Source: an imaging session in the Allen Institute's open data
# A motor cortex neuron that earns water best when a new trial interrupts drinking

For fourteen minutes, one neuron in a mouse's motor cortex controlled a water spout. It won water on only 23 of 60 trials, and the many failures show something about the circuit around it. Two other cells answered the start of a trial just as strongly on failures as on successes, so the start signal was reaching this patch of cortex. What varied was whether the controlling neuron joined in.

The moment it joined in most readily was unexpected. Eight trials began with the mouse licking in the last second, usually because it was still drinking its previous reward. The neuron then responded six times more strongly than after a pause, and all eight trials succeeded. The mouse drank for longer as the session went on, so these trials became more common. Some of what looks like learning here may be one reward setting up the next.

## The circuit and the task

The cells lie 125 micrometres deep in primary motor cortex, in upper layer 2/3. Excitatory neurons in this layer receive input from sensory cortex and thalamus, excite one another, and drive the deeper neurons that send commands out of the cortex. In this five-month-old female mouse they made GCaMP6s, a protein that brightens when a cell fires and dims over a second or so. The experimenter picked 25 cells to follow. Activity below is given as a percentage of each cell's resting fluorescence.

One of the 25 was the conditioned neuron. Each trial opened with the spout pulling back and a tone sounding just under 0.2 s later. When the neuron's fluorescence exceeded a threshold, the spout stepped towards the mouth. Eleven steps within ten seconds made a hit, and the next lick released water. The spout also crept about four steps per trial unaided. A new trial waited until the neuron had been quiet for half a second, but did not wait for licking to stop.

Other work with this task shows that mice raise the conditioned neuron's activity within tens of trials, while most surrounding cells change little (Daie and colleagues, 2026, preprint). This session had one addition. A blue light pulse of about 2.5 s closed each trial, and the microscope was blind while it shone. About three quarters of the session could be seen, but most drinking beyond two seconds after the water could not. On four misses the image was also lost for part of the trial itself.

Ten cells carried nearly all the large task signals. I name them by when they were active: two start cells, two movement cells, the conditioned neuron, one water cell, two drinking cells and two late cells. These are descriptions of hand-picked cells, not cell types. Each of the other fifteen spent under 4% of the time more than 50% above rest.

## The start signal arrives even when the trial fails

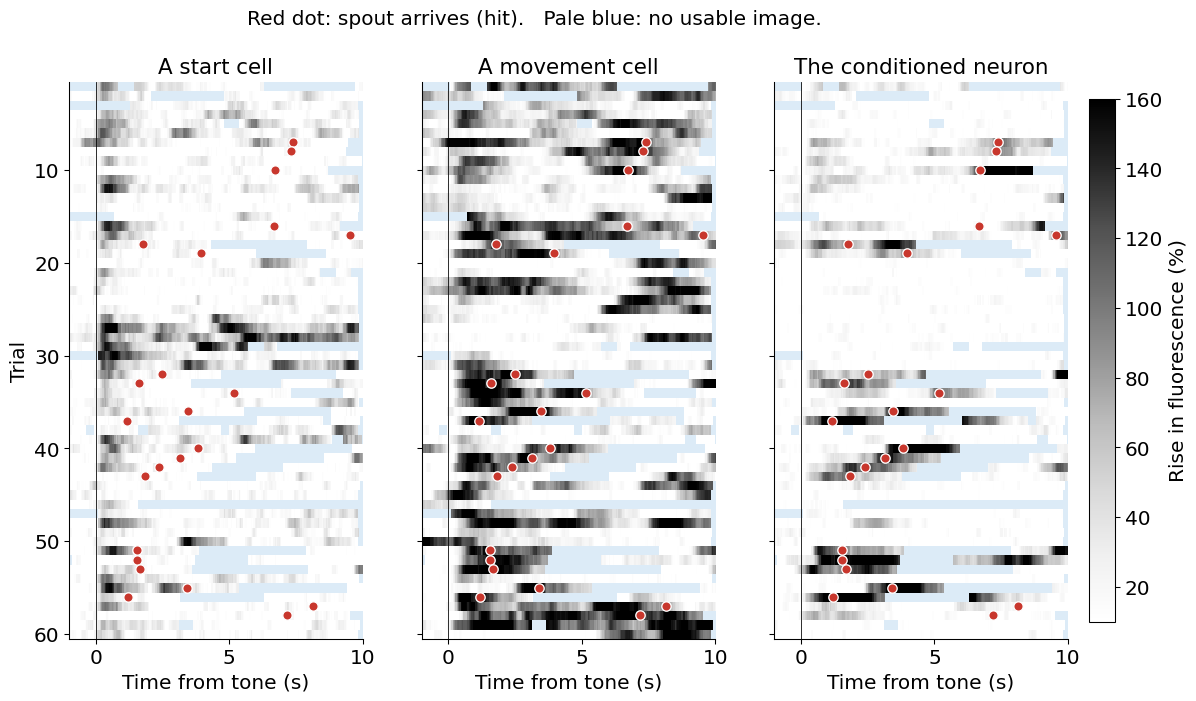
Each row in the figure is one trial, and darker means more active. The start cell on the left marks the tone throughout the session, though not on every trial. The conditioned neuron on the right is nearly silent for long stretches, including twelve misses in a row. These were rarely near misses. The spout typically covered five of the eleven steps, hardly more than its own creep.

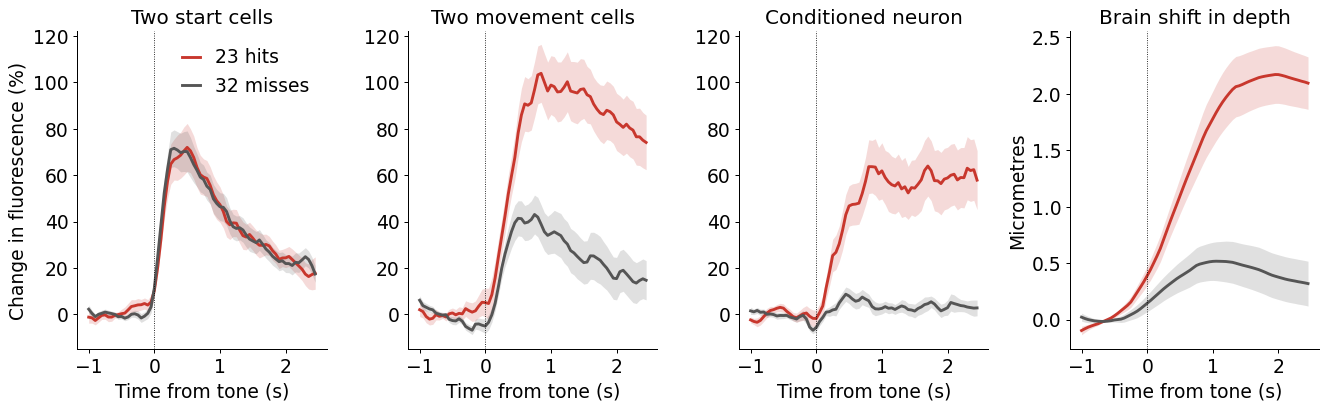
The averages, shown with their standard errors, reveal two waves of activity. The start cells came first and reached half their peak about 0.1 s after the tone. Over the following second they rose by 63% on hits and 63% on misses. The movement cells and the conditioned neuron came about 0.2 s later, reaching half their peak at 0.28 to 0.34 s. This second wave did depend on the outcome. The movement cells rose by 76% on hits and 35% on misses, and the conditioned neuron by 46% and 5%.

The conditioned neuron's difference is built into the task, but that of the movement cells is not. Their rise in the first second ranked a hit above a miss 75% of the time, whereas the start cells predicted nothing. Some of this reflects the state before the trial. About a third of the gap arose because the movement cells were already more active before misses. Among trials that followed a miss, their difference was smaller and not significant.

The start cells probably receive a fast sensory or alerting input, from the tone, the moving spout or both. The second wave seems to need something more, such as readiness to act. The start cells are not pure sensory relays, however. Both also fired at rest. One stayed 87% above its resting level through the middle of the early misses, but only 14% above it on misses from trial 20 onward. Its response to the start of those trials halved, from 116% to 52%. Its sustained drive faded more than its brief drive, as might happen if early arousal wore off.

## The conditioned neuron rides on a larger event

The conditioned neuron seldom fired alone. Of 35 bursts whose beginning was visible, 32 overlapped strong activity in the more active movement cell, against about half expected from the same moments in other trials. The reverse did not hold. Only 33 of that cell's 76 bursts included the conditioned neuron. On 35 imaged misses, the movement cell burst in 25 and the conditioned neuron in just 5. The mouse may therefore have been trying on many failed trials, in a way that did not recruit the one cell that mattered.

The movement cells take their name from indirect evidence. The brain shifts slightly when a mouse moves its body, and these two cells tracked its shift in depth with correlations of 0.69 and 0.55. So did the water cell, at 0.64, but for the start cells the correlations were essentially zero. After the tone, the brain shifted by 2.0 micrometres on hits and 0.4 on misses. Depth was measured only about once a second, which is why its curve above seems to rise before the tone. A change of focus is unlikely to explain the bursts themselves. They were several times larger than anything the shifts did to quiet cells, and at rest the more active cell also burst while the brain moved the opposite way.

This grouping may predate the day's conditioning. In about five minutes of rest, the conditioned neuron had one large episode, lasting roughly ten seconds. It reached 300%, about equal to its highest peak in the task, and the start, movement, water and drinking cells rose with it. From rest to the task, the time it spent more than 50% above baseline went from 5% to 15%. For the movement cells that time went from about 9% to nearly 40%.

The simplest reading is that the mouse used an existing action, which drives the movement cells easily and the conditioned neuron only sometimes. In their moment-to-moment changes, one movement cell loosely led the conditioned neuron by about 0.15 s and the other trailed it by a similar amount. Those delays are far longer than a synapse takes, so the cells may be following successive parts of one action.

## Water starts a precise sequence

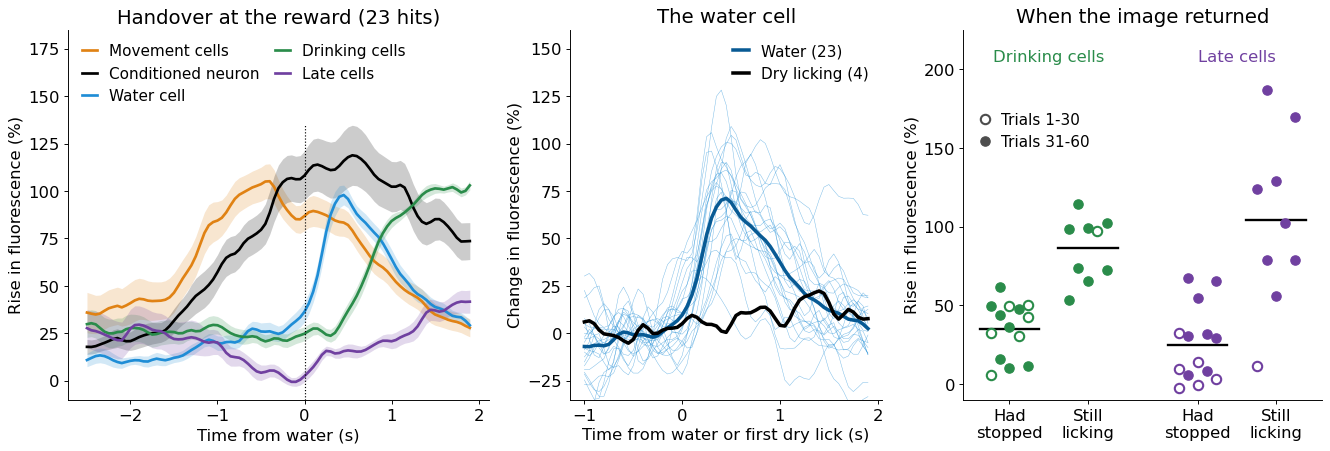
Once water arrived, the circuit became far more regular, as the left panel shows. The movement cells had peaked about half a second earlier and now fell away. The water cell rose on all 23 rewards, by 61% on average, reaching half its peak 0.17 s after the valve opened. The two drinking cells followed, each reaching half its peak at 0.74 s. The water cell came before both of them on at least 22 of the 23 rewards.

The drinking cells reached 85% and 118% above rest. From one reward to the next those levels varied by only 11% and 13% of their means, compared with 57% for the conditioned neuron around the reward.

Licking alone does not seem to account for this sequence. On 19 hits the mouse was already licking before the water came. The water cell's timing scattered by about 0.1 s relative to the valve, but by roughly twice that or more relative to the first lick or the spout's arrival. In four bouts of licking at a dry spout, shown in the middle panel, it rose by only 6%. The drinking cells rose by about 12% in those bouts, against 64% and 92% after water. The dry bouts were few and brief, so this contrast is suggestive.

The water cell may be driven by the feel of the drop, the click of the valve, or a movement made on receiving it. Water was not essential, for the cell twice exceeded 100% in mid-trial with no water and no licks. The drinking cells probably follow the steady mouth movements and posture of consumption. None needs to encode reward value. In classical conditioning, motor cortex pyramidal cells have been reported to respond to a novel reward and then habituate over a week (Lee and colleagues, 2022). Over this much shorter span the water cell did not weaken. It reached 80% above rest on the first seven rewards and 89% on the remaining sixteen.

## Two cells build up slowly during a drink

The two late cells seemed to appear halfway through the session. In the two seconds following the light pulse, roughly four to seven seconds after the water, they averaged 10% above rest in the first half and 75% in the second. That looks like a newly learned reward response. Yet just before the pulse they had reached similar levels in both halves, 33% and 41%.

The mouse's behaviour offers a plainer explanation. It licked about seven times a second, and its median drinking bout lengthened from 3.5 to 5.4 s. Short bouts ended while the microscope was blind, whereas long ones were still going when the image returned. As the right panel above shows, the late cells averaged 104% after the nine rewards on which the mouse was still licking, and 25% after the fourteen on which it had stopped. The contrast held within the second half alone, so slow drift does not produce it. The drinking cells showed the same split, at 86% and 35%.

The two pairs differed in how fast they rose. The drinking cells reached a plateau within about 1.5 s and stayed near it. The late cells climbed from about 40% at two seconds to over 100% late in long drinks, so they may receive a drive that builds with continued licking. One observation resists this account. The only long bout in the first half, lasting six seconds, barely recruited them, so a real change in these cells remains possible.

## Interrupted drinking favours the conditioned neuron

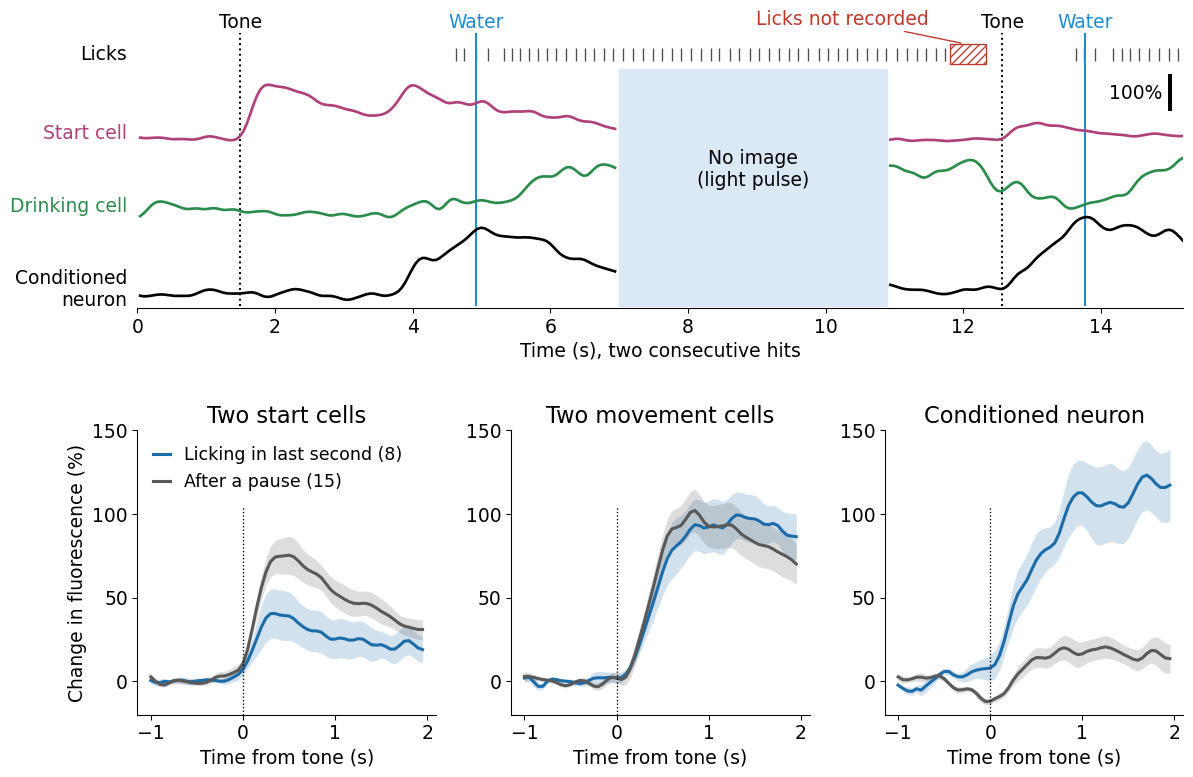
Long bouts ran into the next trial. The upper traces show two consecutive hits. On the first, the start cell responds strongly and the conditioned neuron waits more than two seconds. The mouse is still drinking as the second trial approaches. Now the start cell responds weakly, the drinking cell falls away, and the conditioned neuron climbs at once.

The lower panels compare the 23 trials that followed a reward. In eight, the mouse licked within about a second of the tone. Licks went unrecorded for half a second between trials, but six of these bouts ran right up to that gap, and in four the tongue was still touching the spout after it. Most were therefore probably cut short by the retreating spout. One other bout ran to within 0.3 s of the gap, and the eighth case was a lone lick. In the other fifteen trials, the mouse had paused for 1.9 to 5.7 s.

The conditioned neuron rose by 79% in the first group and 13% in the second, from similar starting levels. Shuffling the trials produced a difference this large about once in ten thousand tries, and it held within the second half alone. All eight trials were hits, with a median time to arrival of 1.7 s. Seven of the other fifteen were hits, taking 5.2 s.

This was not a general rise in excitability. The movement cells responded about equally in the two groups. The start cells responded half as much after licking, 35% against 70%, and not at all on the four trials with the tongue certainly at the spout. Drinking may close the route by which the start signal reaches them, and the conditioned neuron did not need their response.

The tone may not even be necessary. Twelve drinking bouts lasted 4.4 s or more, and five ended well before the next trial. In four of these, the conditioned neuron burst to between 147% and 264% around the last lick, with little activity in the movement cells. Those bursts earned nothing and postponed the next trial, which itself made such drinks likelier to finish undisturbed.

The neuron therefore seems to have two routes to firing, one shared with the movement cells and another tied to the end of a long drink, whether chosen or forced. My guess is that it takes part in a change of posture as drinking stops. Release from inhibition that builds during drinking would also fit, as would an eager mouse reaching after the spout. I found this pattern by exploring the data, and it rests on few trials, so it needs confirming in another session.

## Performance improved, but in runs

Hits rose from 7 in the first 30 trials to 16 in the last 30, and the median time to arrival fell from 6.7 to 2.4 s. The conditioned neuron's mean activity between the tone and the outcome rose from 13% to 38%. That was the largest increase among the 25 cells, with one movement cell next. The experimenter lowered the threshold slightly between trials 15 and 30. This roughly offset the fading of the fluorescence, and the threshold stayed about 30% to 40% above the neuron's resting level.

Progress was uneven. A hit followed 65% of hits but only 22% of misses, more clustering than shuffling within each half produced (p = 0.002). Such runs alone would split the hits this unevenly about one time in seven, so the rise in hit rate is weak evidence of learning. On misses the neuron was as quiet late in the session as early. Its average response to the start signal went from 14% to 29%, but seven of the eight trials that began with licking fell in the second half. With those eight set aside, it did not grow: 13% in the first half and 11% in the second.

Carry-over from drinking is not the whole explanation, because the remaining hits also became faster, from 7.0 to 3.4 s. Something else improved within the trial. It could be the local synaptic change that other work on this task supports, or the mouse making a useful movement sooner. This session cannot separate them.

## Apparent suppression, and the blue light

Several cells looked briefly suppressed. Nine quiet cells dimmed by 7% on average just after the tone, and seven cells dimmed by 5% to 16% just before water. These dips are probably mechanical. The dip after the tone took only a few tenths of a second, faster than the indicator fades, in cells that had almost no activity to lose. Brain shifts measured at other times partly predicted which cells would dim before water, with a correlation of about 0.5. The better candidates for a real loss of drive are the movement cells during drinking. Even there, the fluorescence cannot distinguish inhibition from withdrawn excitation.

The blue light left no clear immediate trace. Across 31 misses, no cell differed reliably between just before and just after the pulse, allowing for the number of cells tested. The records do not say what the light was for, or what had been injected into the brain at surgery. The pulses were adjusted to fill about one sixth of the time. This resembles the intermittent schedule used to activate a light-sensitive blocker of the plasticity enzyme CaMKII (Widmer and colleagues, 2022), but that link is only a guess. There was no block of trials without light, so neither the many failures nor the improvement can be attributed to it.

In this one mouse, the conditioned neuron kept its place among cells concerned with starting, moving and drinking. It earned water most reliably when a new trial caught the animal still at the spout.

